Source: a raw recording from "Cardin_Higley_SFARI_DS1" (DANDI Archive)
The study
MeCP2 regulates gene expression; its loss causes Rett syndrome and its excess causes MECP2 duplication syndrome. The collection was made to compare large-scale neocortical activity in awake, head-fixed control, MeCP2 knock-down and MeCP2 overexpression mice.

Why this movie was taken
It is one of many recordings, from the CRISPR control group, and was not chosen for what it shows. Dorsal neocortex, both hemispheres, is seen from above by widefield imaging of GCaMP (470 nm excitation, 10 Hz), which brightens with pooled activity of many cells; the authors corrected for blood flow. Left: fluorescence, fixed contrast, gamma 0.7. Right: dF/F against each pixel's clip mean, -2.5% (black) to +4.6% (white), smoothed. Midline and rear-vein changes are likely residual blood signal; mottling is noise. No stimulus is listed. Wheel running (2 s means): about 24-30 s (up to 7 cm/s), 34-48 s (up to 24 cm/s), and from about 58 s (4 cm/s); otherwise 0. Face movement was also recorded. The 59.7 s excerpt has 200 frames, three raw frames averaged in each (0.3 s); the image was subsampled and enlarged. Motion and bleaching are uncorrected; scale and orientation are unknown.

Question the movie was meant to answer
How does calcium signal vary across the dorsal neocortex over time, and does it relate to running or face movement?

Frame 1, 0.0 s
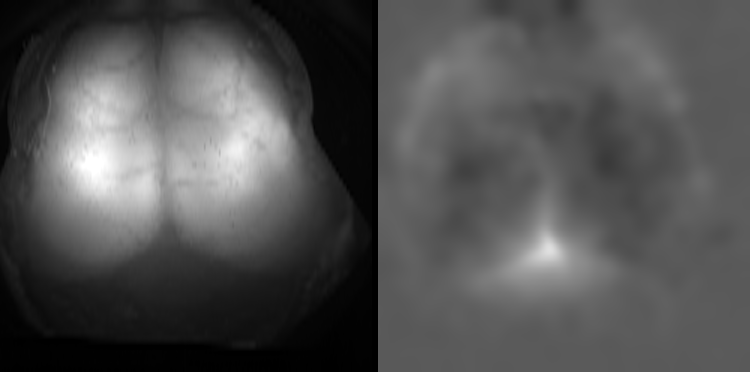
The dorsal neocortex of an awake mouse lies exposed to view as two hemispheres divided by the midline sinus, crossed by fine, light-absorbing vessels. Calcium enters neurons when they fire and receive synaptic input, and GCaMP brightens as it binds that calcium. Each point therefore pools many cell bodies, dendrites and axons, and cannot resolve single spikes. Raw brightness, strongest mid-hemisphere, mostly reflects expression and illumination; the dF/F map is the better guide to activity. Thalamic input, long-range and callosal connections, and neuromodulators such as acetylcholine and noradrenaline link cortical areas, and in other mouse work arousal and running shift activity across much of this sheet. The recording asks whether that happens here, in a control animal with no listed stimulus.

The wheel is still and the face-movement record is low (about 15 on its 0-100 session scale), so the mouse is probably resting quietly. Cortex as a whole sits close to its clip mean, an average that includes the runs. The deepest dips, under 1%, lie in roughly matching central-lateral patches on the two sides, as would be expected if paired areas share input. The anterior and lateral margins are marginally higher. The strongest signal, at the rear where the midline and transverse veins meet (about 3.5%), is probably residual blood volume or oxygenation change rather than neuronal firing.

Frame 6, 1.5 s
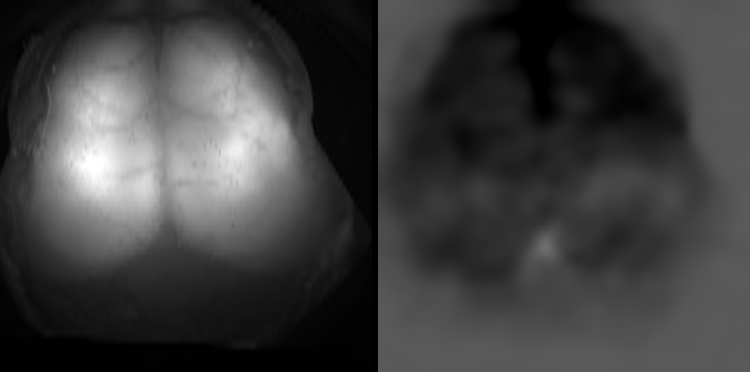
The neocortex drops into a widespread low in calcium signal, without any wheel movement. The paired central-lateral dips fade by 0.6 s; the decline then spreads across both hemispheres from about 0.9 s and steepens by 1.5 s, to about -1.5% overall. It is strongest in the anterior cortex on both sides, near -2%, while posterior-lateral cortex is relatively spared, more clearly in one hemisphere.

A fall shared by both sides within about a second fits many neurons reducing their firing and synaptic input together, with calcium then being pumped out of the cytoplasm. In other quiet awake mice, such slow swings can accompany shifts in arousal or shared thalamic and callosal drive; which applies here is a guess. The anterior midline darkens first, from 0.3 s, and probably reflects sinus blood, so incompletely corrected haemoglobin absorption may also deepen the neighbouring cortical drop.

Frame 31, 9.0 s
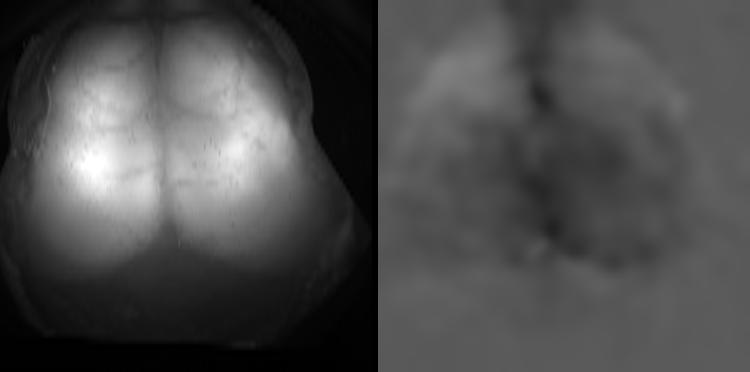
The neocortex keeps fluctuating while the wheel is still, so its activity is changing without running. The deep low was brief: both hemispheres are back within about 0.5% of their means by 2.7 s. Two more broad lows follow, at 4.8 s and 6.3-6.6 s, each a little over 1% deep. Between them, at 5.4-5.7 s, the anterior-lateral cortex rises on both sides while paired central patches fall, and at 8.7-9.0 s a weaker version of this anterior-high, central-low pattern returns.

This recurring, mirrored pattern suggests that frontal, probably motor-related, networks and central areas can shift in opposite directions, each side coordinated through callosal or shared subcortical input. A compact lateral patch in one hemisphere also rises alone, most clearly at 6.0 s, when it stands near 0.8% while cortex as a whole is below its mean, and faintly at 3.3 and 8.4 s; local neurons firing together fit this better than blood flow does. The 2 s face-movement averages stay low (about 11-24 of 100), but brief twitches would not show in them.

The broad lows are harder to read. The anterior sinus darkens strongly in all three, so blood absorption may deepen them; the rear veins, however, are near or above their mean as the first bottoms out and dark in the others, so the cortical lows do not simply follow the rear-vein signal.

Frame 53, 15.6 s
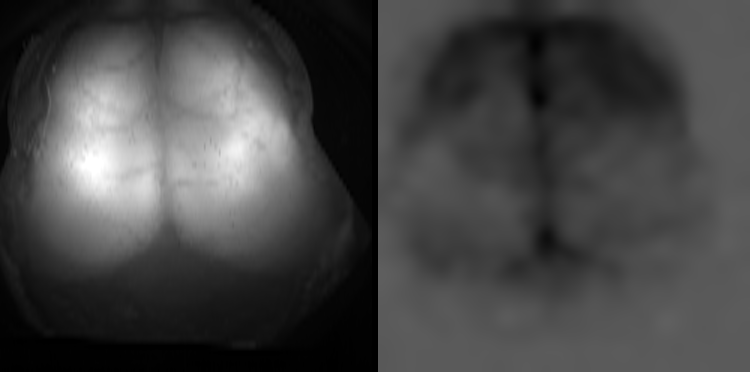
The resting neocortex now shows the reverse of its earlier layout: frontal areas fall on both sides while central and posterior areas hold near their means, at 9.9-10.2 s. By 10.5 s the frontal fall has largely lifted and central and posterior cortex rises on both sides to roughly 0.5%, a brief mirrored swing. The frontal-weighted fall recurs at 11.4-11.7 s and, more strongly, at 15.6 s, when frontal and anterior-lateral cortex reach about -1.5%. The frontal and central networks thus seem able to swing in either direction, probably as local drive or shared input shifts between them.

A compact lateral patch in one hemisphere also rises from 9.6 to 10.2 s and again at 14.4 s, each time with a weaker partner on the other side at first. The second rise lies where the patch appeared earlier; the first drifts rearward from it. Such focal, partly paired rises, away from the darkened sinus, fit local populations firing together better than blood flow does. They may lie in somatosensory cortex, perhaps driven by face or limb movement too brief for the low 2 s face averages, but neither area nor cause is established.

A broad low between them, building at 12.3 s and deepest at 12.9 s (about -1.4%), accompanies strong sinus darkening, so blood may contribute. The wheel remains still throughout.

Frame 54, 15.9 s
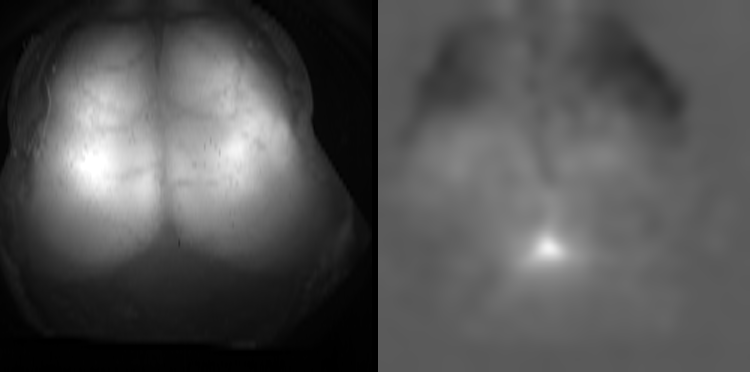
The anterior-lateral cortex stays low on both sides, near -0.8%, while central cortex rises to about 1% above its mean in both hemispheres, so the frontal-low, central-high layout outlasts, and even sharpens through, a sudden change in the vascular signal. Within 0.3 s the anterior sinus returns close to its mean and the rear vein confluence swings from strongly below its mean to strongly above. The medial frontal cortex recovers most of the way along with the sinus, so its darkness at 15.6 s may have been partly blood absorption. The lateral frontal low lifts by only about half, which strengthens the case that neurons there really are less active.

The vein reversal is unlikely to be blood flow responding to local firing, since in other mouse work that response takes about a second. A pressure change in venous blood from breathing or posture, or vertical brain movement, is more likely; the tissue pattern does not shift sideways by a measurable amount. The step in cortex could share some of that vascular error, since every region brightens at least a little. The wheel is still.

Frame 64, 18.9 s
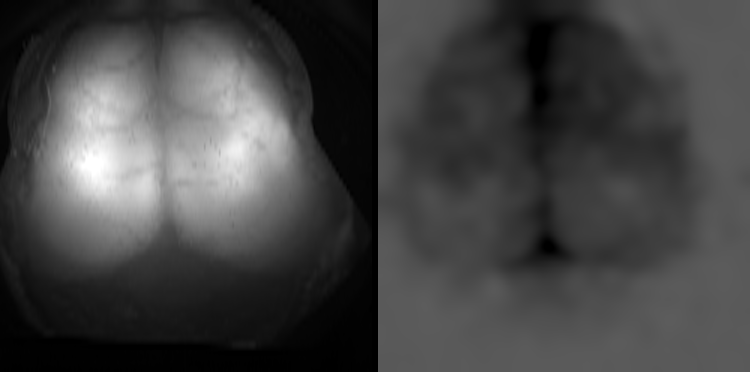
The neocortex passes through two more brief broad lows while the wheel stays still. The frontal low eases to within about 0.3% of the mean by 16.2 s, though still below central cortex, then returns and at 16.8 s becomes the deepest part of a hemisphere-wide drop, at -1.2 to -1.5%. By 17.4 s both hemispheres are close to their means. Frontal cortex therefore ran below central cortex for over a second, which suggests a real, if uneven, reduction in local firing and input. At 17.7-18.0 s lateral cortex rises slightly, mostly along one frontal margin. At 18.3 s frontal areas dip again while paired posterior-lateral patches hold up, before most of the cortex falls at 18.9 s.

The second low is less certain to be neuronal, because the whole sinus and the rear confluence are at their darkest of these 3 s together with it. The confluence, however, declines over about 3 s while cortex falls, recovers and falls again, so blood there cannot explain the whole sequence. Shared thalamic or neuromodulatory drive could be waxing and waning, but its source is not visible.

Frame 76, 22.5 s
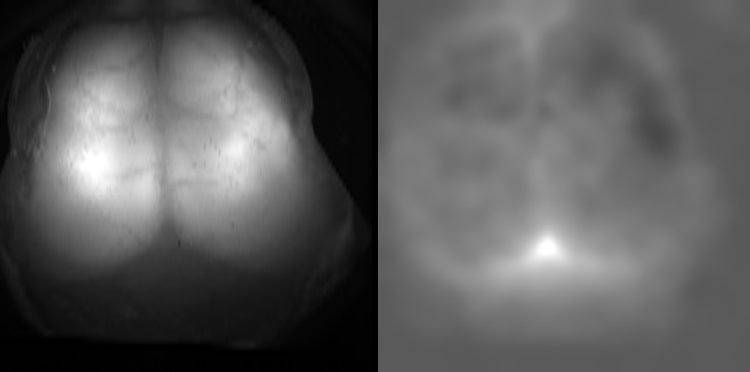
The neocortex recovers quickly from its broad low, reaching near its mean by 19.2 s, hovers there for about 3 s, and then steps up at 22.5 s to roughly 0.6% above it over most of both hemispheres, shortly before the wheel record shows running. This could be arousal or movement preparation recruiting cortical neurons, and in other mice cortex-wide activity ramps up before self-started walking [PMC10120783], but the 2 s wheel averages cannot time the onset precisely and face movement is still low. Blood probably contributes, because the rear confluence swings from very dark to the brightest point and the brightening spreads along the transverse veins and behind the cortex.

The recovery is uneven. Lateral cortex rises first, by 19.5 s, more strongly in one hemisphere, and there the compact lateral patch rises again at 20.4-20.7 s, about 1% above the rest of cortex. Nearly the same place is the deepest dip at 22.2-22.5 s, with weaker frontal dips on the other side. A local population that is active and then quieter, against the surrounding rise, fits this better than a shared vascular change. The confluence stays dark at 19.5 and 20.7 s, when much of cortex has recovered, so it does not set the cortical signal.

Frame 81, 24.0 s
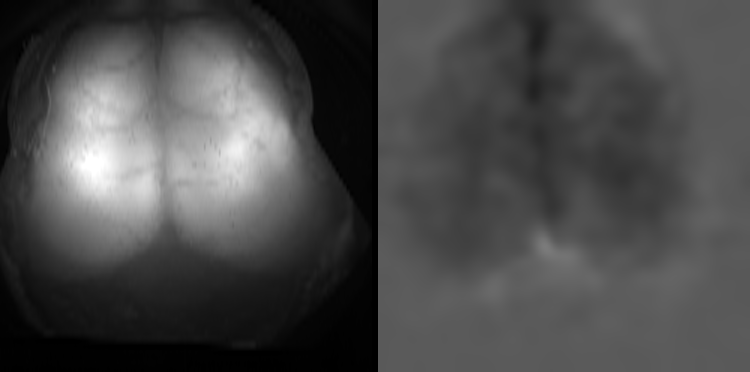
The neocortex gives up its raised state and falls back to about -0.6%, close to its average through the opening rest (-0.5%), just as the wheel record places the start of running; activity does not simply ramp up into this bout. Both hemispheres stay modestly above their means until 23.4 s, peaking near 0.9% at 23.1 s, and the focal lateral and frontal dips fade by 23.1 s, so that local pause was short. Calcium signal then slips to about its mean by 23.7 s, with paired central-lateral areas slightly lower, and falls across both sides by 24.0 s.

This weakens my suggestion that the earlier rise was movement preparation. In other mice, running onset raises activity across much of cortex [PMC10120783]; here the 2 s wheel averages cannot say whether the first steps have begun.

Neurons on both sides may be losing shared drive, but the midline sinus darkens from 23.4 s, ahead of most of the cortical fall, so residual blood signal could contribute. The rear confluence stays slightly bright at 24.0 s, so the vascular signal is not uniform.

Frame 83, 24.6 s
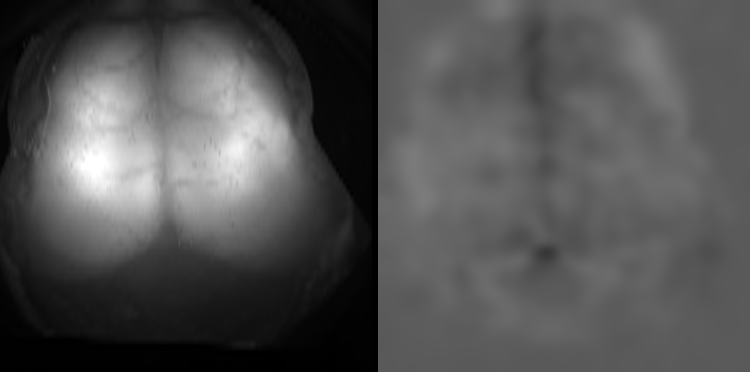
The neocortex reverses its drop within 0.6 s, around the start of running in the wheel record. Both hemispheres are close to their means by 24.3 s, apart from lingering central-lateral dips, and slightly above them, by about 0.4%, at 24.6 s. The fall at 24.0 s was therefore a brief return to the resting level, not a lasting response to running. The lateral margins rise most, especially the anterior-lateral edge of one hemisphere, while medial frontal cortex lags.

A rise shared by both sides at this point fits arousal and locomotor input recruiting neurons. In other mice, cholinergic and noradrenergic axons become active around running onset [PMC10238096], but here the rise is small, no larger than swings seen at rest, so the link is tentative.

The rear confluence goes from bright to dark as cortex rises, and the anterior sinus stays dark, so cortex is not simply following the large veins. The tissue pattern does not shift sideways measurably, so sliding of the brain is an unlikely source; vertical movement is not excluded and could affect the bright margins.

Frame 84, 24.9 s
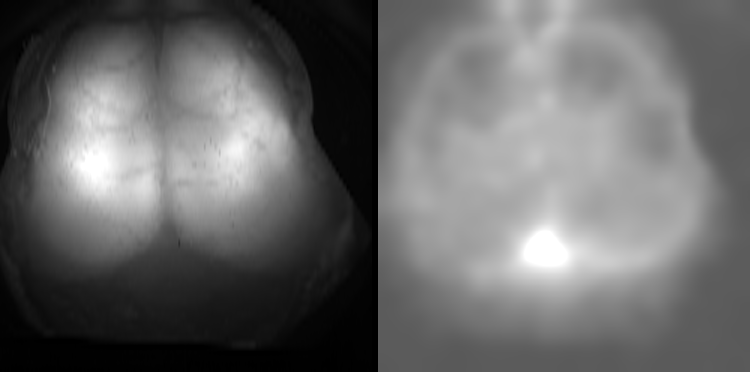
The neocortex brightens abruptly across both hemispheres as running gets under way, going from barely above its mean to roughly 2% above it within 0.3 s. This is the largest broad rise so far, about twice the highest resting level. Such a shared increase fits arousal and locomotor signals depolarising many neurons together; in other mice, self-started walking also brings widespread cortical increases [PMC10120783].

The rise is uneven: central and posterior cortex gain most, to 2-2.5%, while paired frontal patches and a lateral patch in one hemisphere lag at 1-1.5%. Those areas are probably recruited less or later, since a uniform change in light would not spare them.

Part of the rise is probably not neuronal. The rear confluence flips from dark to beyond the scale's top, the anterior sinus swings from below its mean to about 2.5% above it, and brightening follows the transverse veins, cortical margins and tissue behind the cortex. Displaced venous blood or vertical brain movement during the first steps could do this, although the tissue pattern shifts sideways by less than about a tenth of a camera pixel, too little to explain a 2% rise. The neuronal share remains uncertain.

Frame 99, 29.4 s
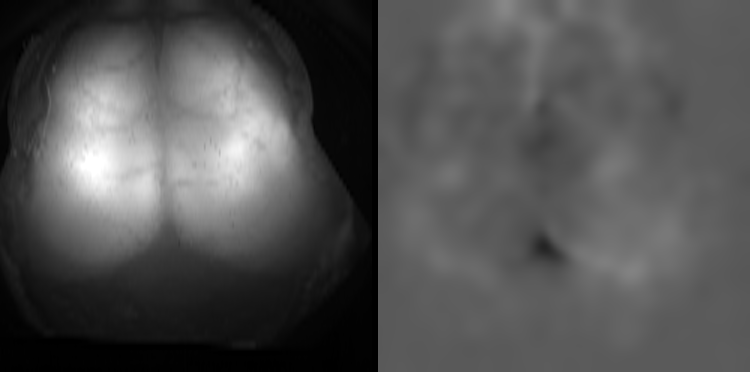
The neocortex reaches its strongest response early in the run, then fades while retaining central foci. At 25.2-25.5 s both hemispheres average about 3% above their means, and mirrored central-lateral patches reach the scale's top, 4.6%, merging with the bright anterior sinus. By 25.8 s the patches stand out at about 4% over a broad 2.5%. Their paired position fits limb somatosensory and motor neurons driven by stepping commands and sensory feedback, though the areas are not identified. They weaken but stay above their surroundings at 27.0 s, when posterior-lateral cortex is also high; frontal areas and one lateral patch still lag.

At 27.0 s the rear confluence swings to black and the posterior midline darkens while both hemispheres stay near 1.5%, which strengthens the neuronal reading of the rise at 24.9 s.

The fade is already half complete by 26.7 s, while the wheel still averages 7 cm/s. One hemisphere then falls sooner, by 28.5 s, the other keeps a central-lateral focus beside a bright transverse vein, and by 29.4 s both are near their means. Activity is thus front-loaded, as in other mice, where it declines from starting to steady walking [PMC10120783]; slowing to 2 cm/s over 28-30 s probably completes the fall. Face movement stays high (about 45 of 100) over 26-30 s, so cortex is not simply following it.

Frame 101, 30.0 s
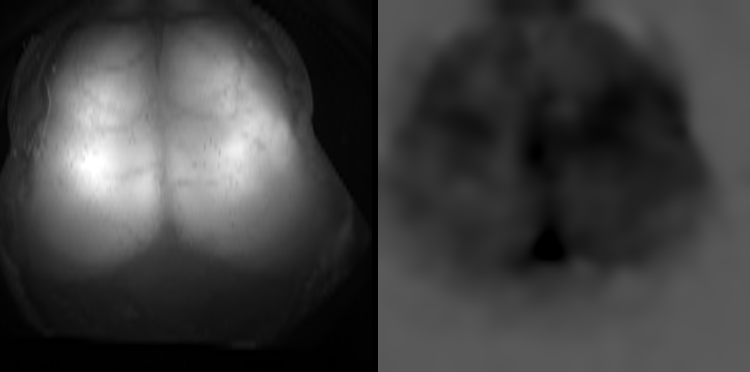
The neocortex swings from near its mean into a deep, broad low within 0.6 s, as the wheel record places the end of running. One hemisphere leads at 29.7 s, mainly in anterior-lateral cortex, although it still held the stronger central-lateral focus at 29.4 s. By 30.0 s both sides are roughly 1.5% below their means, deepest in a band from anterior-lateral to central cortex on the leading side, with a smaller partner opposite.

Loss of locomotor and arousal drive could let neurons on both sides fall quiet together, while calcium is cleared from their cytoplasm. Similar lows occurred at rest, however, so the link to stopping is only suggestive.

Blood probably deepens the low: the rear confluence, already dark at 29.4 s, grows darker and larger, the mid-sinus darkens, and tissue beyond the cortex's front edge dims too. The one-sided start and patchy depth are harder to explain by a shared vascular change, and favour some real neuronal decline.

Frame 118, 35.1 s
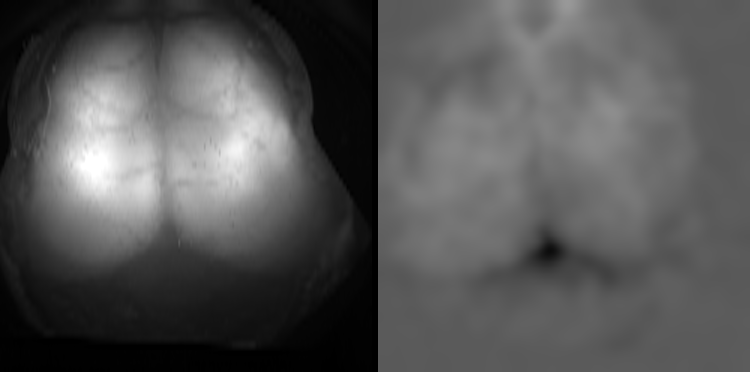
The neocortex rises broadly as the second run begins in the wheel record. Both hemispheres are at about their resting level at 34.2 s (-0.6%), with small paired central-lateral dips, and roughly 0.7% above their means by 35.1 s. Central-lateral areas become among the highest regions on both sides, slightly over 1%, while frontal patches lag. This repeats the central bias of the first bout, which strengthens the link to running; arousal and limb-related input probably recruit these neurons together.

The rear confluence stays dark this time, whereas it was bright at 24.9 s, so brightening there is not needed for a cortical rise. The anterior sinus borders do brighten, so blood or movement may still add to the signal nearby.

Before this, the post-run low deepened to about -1.8% at 30.3 s, became more even across the two sides by 30.9 s, and largely lifted by 31.8 s, with a smaller dip at 32.1 s. Paired frontal areas rose slightly at 33.0 s, then sank. The low was slightly deeper and longer than those of the opening rest, perhaps reflecting a short withdrawal of drive after the first run.

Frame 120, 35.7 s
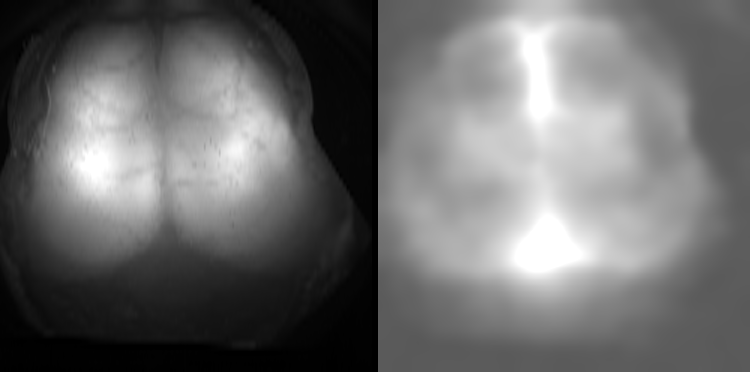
The neocortex strengthens its running response in two steps. By 35.4 s central areas rise on both sides, led by a compact central-lateral patch in one hemisphere at roughly 2.7% above its mean, while the rear confluence is still dark. By 35.7 s the partner area has caught up, so paired central regions now stand near 3% over a broad 2%. Arousal and limb-related input probably recruit one side slightly earlier, perhaps reflecting step phase, but 0.3 s frames cannot resolve that.

Frontal patches and a lateral area in the leading hemisphere again lag, as in the first run, so this looks like a repeatable locomotor pattern.

The anterior sinus already stands about 3.4% above its mean at 35.4 s, so the first step is not free of vascular signal; the off-midline patch is its best evidence for neuronal activity. The second step is less secure still, because the confluence flips past the scale's top and tissue behind the cortex brightens. Displaced venous blood could contribute, as could vertical brain movement, a known artefact of motor behaviour in mouse imaging [PMC7318612]; sideways movement is too small to matter here.

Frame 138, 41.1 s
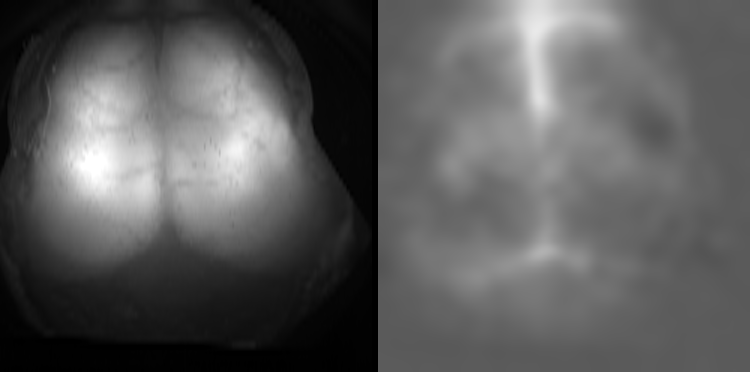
The neocortex gives up most of its broad running response while the mouse is still running, leaving a smaller, patterned response. Both hemispheres peak near 2.8% at 36.3 s, stay roughly 2% above their means until 37.8 s, then fall to about 1% by 38.4 s. The wheel averages its fastest, 24 cm/s, over 38-40 s, so this fade is not explained by slowing. Adaptation of the arousal or locomotor drive is therefore likelier; in other mice cortical activity also drops after starting, and with increasing speed [PMC10120783]. Even at 41.1 s cortex sits about 0.7% above its mean, more than 1% above its level at rest.

The mirrored central regions narrow by 37.5 s to a compact central-lateral patch, clearest in the hemisphere that rose second at 35.4 s. It outlasts the broad fall and has a weaker partner band at 40.2 s, fitting somatosensory or motor neurons still driven by stepping. The lagging lateral area opposite only just returns to its mean at 39.0 s and again at 41.1 s, staying roughly 0.7-1% below the rest of cortex, perhaps through inhibition or weaker input.

Blood or brain movement probably inflated the early plateau, because the rear confluence loses its saturation as cortex falls. It rebrightens to the scale's top at 39.0 s without restoring the broad cortical rise.

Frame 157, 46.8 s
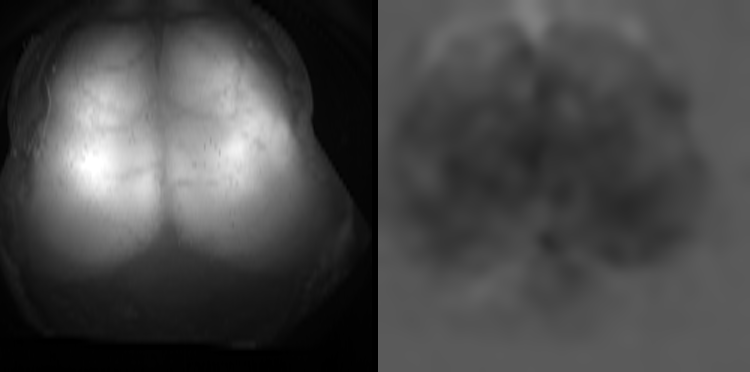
The neocortex loses its remaining running response and drops below its mean by 46.8 s, as the wheel slows to a 2 cm/s average over 46-48 s. Before that, both hemispheres rebound to roughly 1-1.3% above their means at 42.0-42.9 s, settle near 0.4% by 43.8 s, and rise slightly again at 44.4-44.7 s. Paired central patches rise again at 45.9 s while posterior-lateral cortex dips slightly, so limb-related neurons may still be driven as broader arousal input fades. Face movement falls too, from about 35 to 24 of 100.

The fall reaches about -0.7% overall and -1.2% in its deepest parts by 46.8 s, so it is shallower than the low ending the first run, but it comes at a similar point, which strengthens the link to slowing or stopping; 2 s averages cannot time it. Its layout differs: central and posterior cortex is lowest, while anterior margins are relatively spared.

Blood may deepen it, since the sinus and confluence lose their brightness together with cortex. Yet the confluence was darker at 45.0 s with cortex near its mean, so widespread neuronal withdrawal probably contributes.

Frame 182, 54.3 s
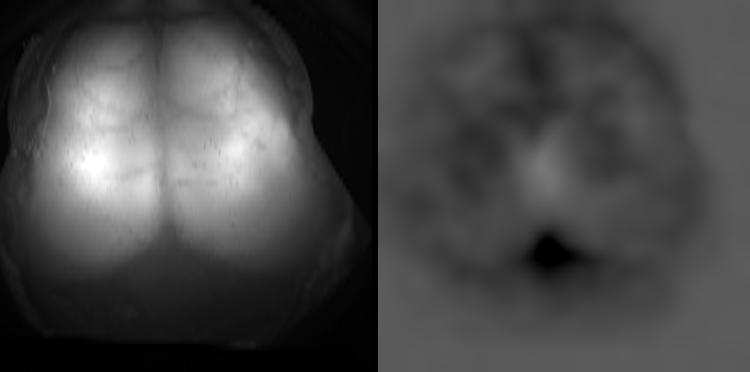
The neocortex sinks further as the second run ends, so the drop at 46.8 s was only the start of a larger withdrawal. Both hemispheres fall to roughly 1.6-1.7% below their means at 48.6-49.2 s, deepest in paired central-lateral patches at about -2.3%, while frontal areas are somewhat spared and one lateral patch clearly so. The layout roughly inverts the running pattern: regions that gained most now lose most, as expected if limb-related and arousal drive to those neurons is withdrawn. Running also raised the clip mean there, which exaggerates the inversion.

Sinus darkening probably deepens the trough. Yet by 50.1-50.4 s cortex is back at or slightly above its mean with the rear confluence still black, so the recovery is at least partly independent of that vein.

At rest, paired central-lateral dips return from 51.0 s and deepen by 51.9 s. A weaker broad low follows at 53.1-53.4 s; at 53.1 s it spares a compact lateral patch where focal rises appeared during the first rest, suggesting locally sustained firing. By 54.3 s most cortex is about 0.7% below its mean, close to its usual resting level; the mid-sinus brightening may be medial cortex or blood.

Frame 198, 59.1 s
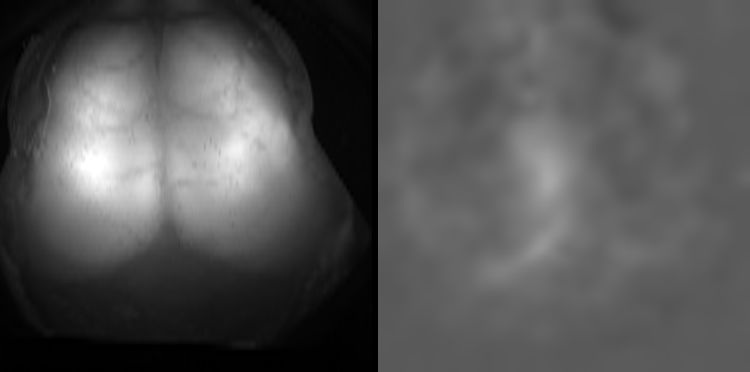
The neocortex moves from a patterned low to a small rise around the time the wheel record places the third run. At 55.8 s central and posterior cortex falls about 1.2-1.7% below its mean, but paired frontal areas hold up and by 56.7-57.0 s stand slightly above theirs. Frontal and central networks thus separate again. A similar frontal rise came before the second run, so it may reflect motor preparation or face movement, but it also occurred at 5.4 s without running.

Cortex is back near its mean by 57.6 s, when the compact lateral patch rises in one hemisphere to about 1%. At 58.2 s most of both sides is slightly up, averaging 0.4% and reaching about 1.2% in posterior cortex of one hemisphere, while frontal areas lag. This is no larger than swings seen at rest, so it cannot be credited to running; it fades by 58.8 s, and cortex is only 0.2% above its mean at 59.1 s. Since the wheel averages 4 cm/s over 58-60 s, stepping may not yet have begun.

The brightness then left along the midline and one transverse vein is probably mostly blood or brain movement.

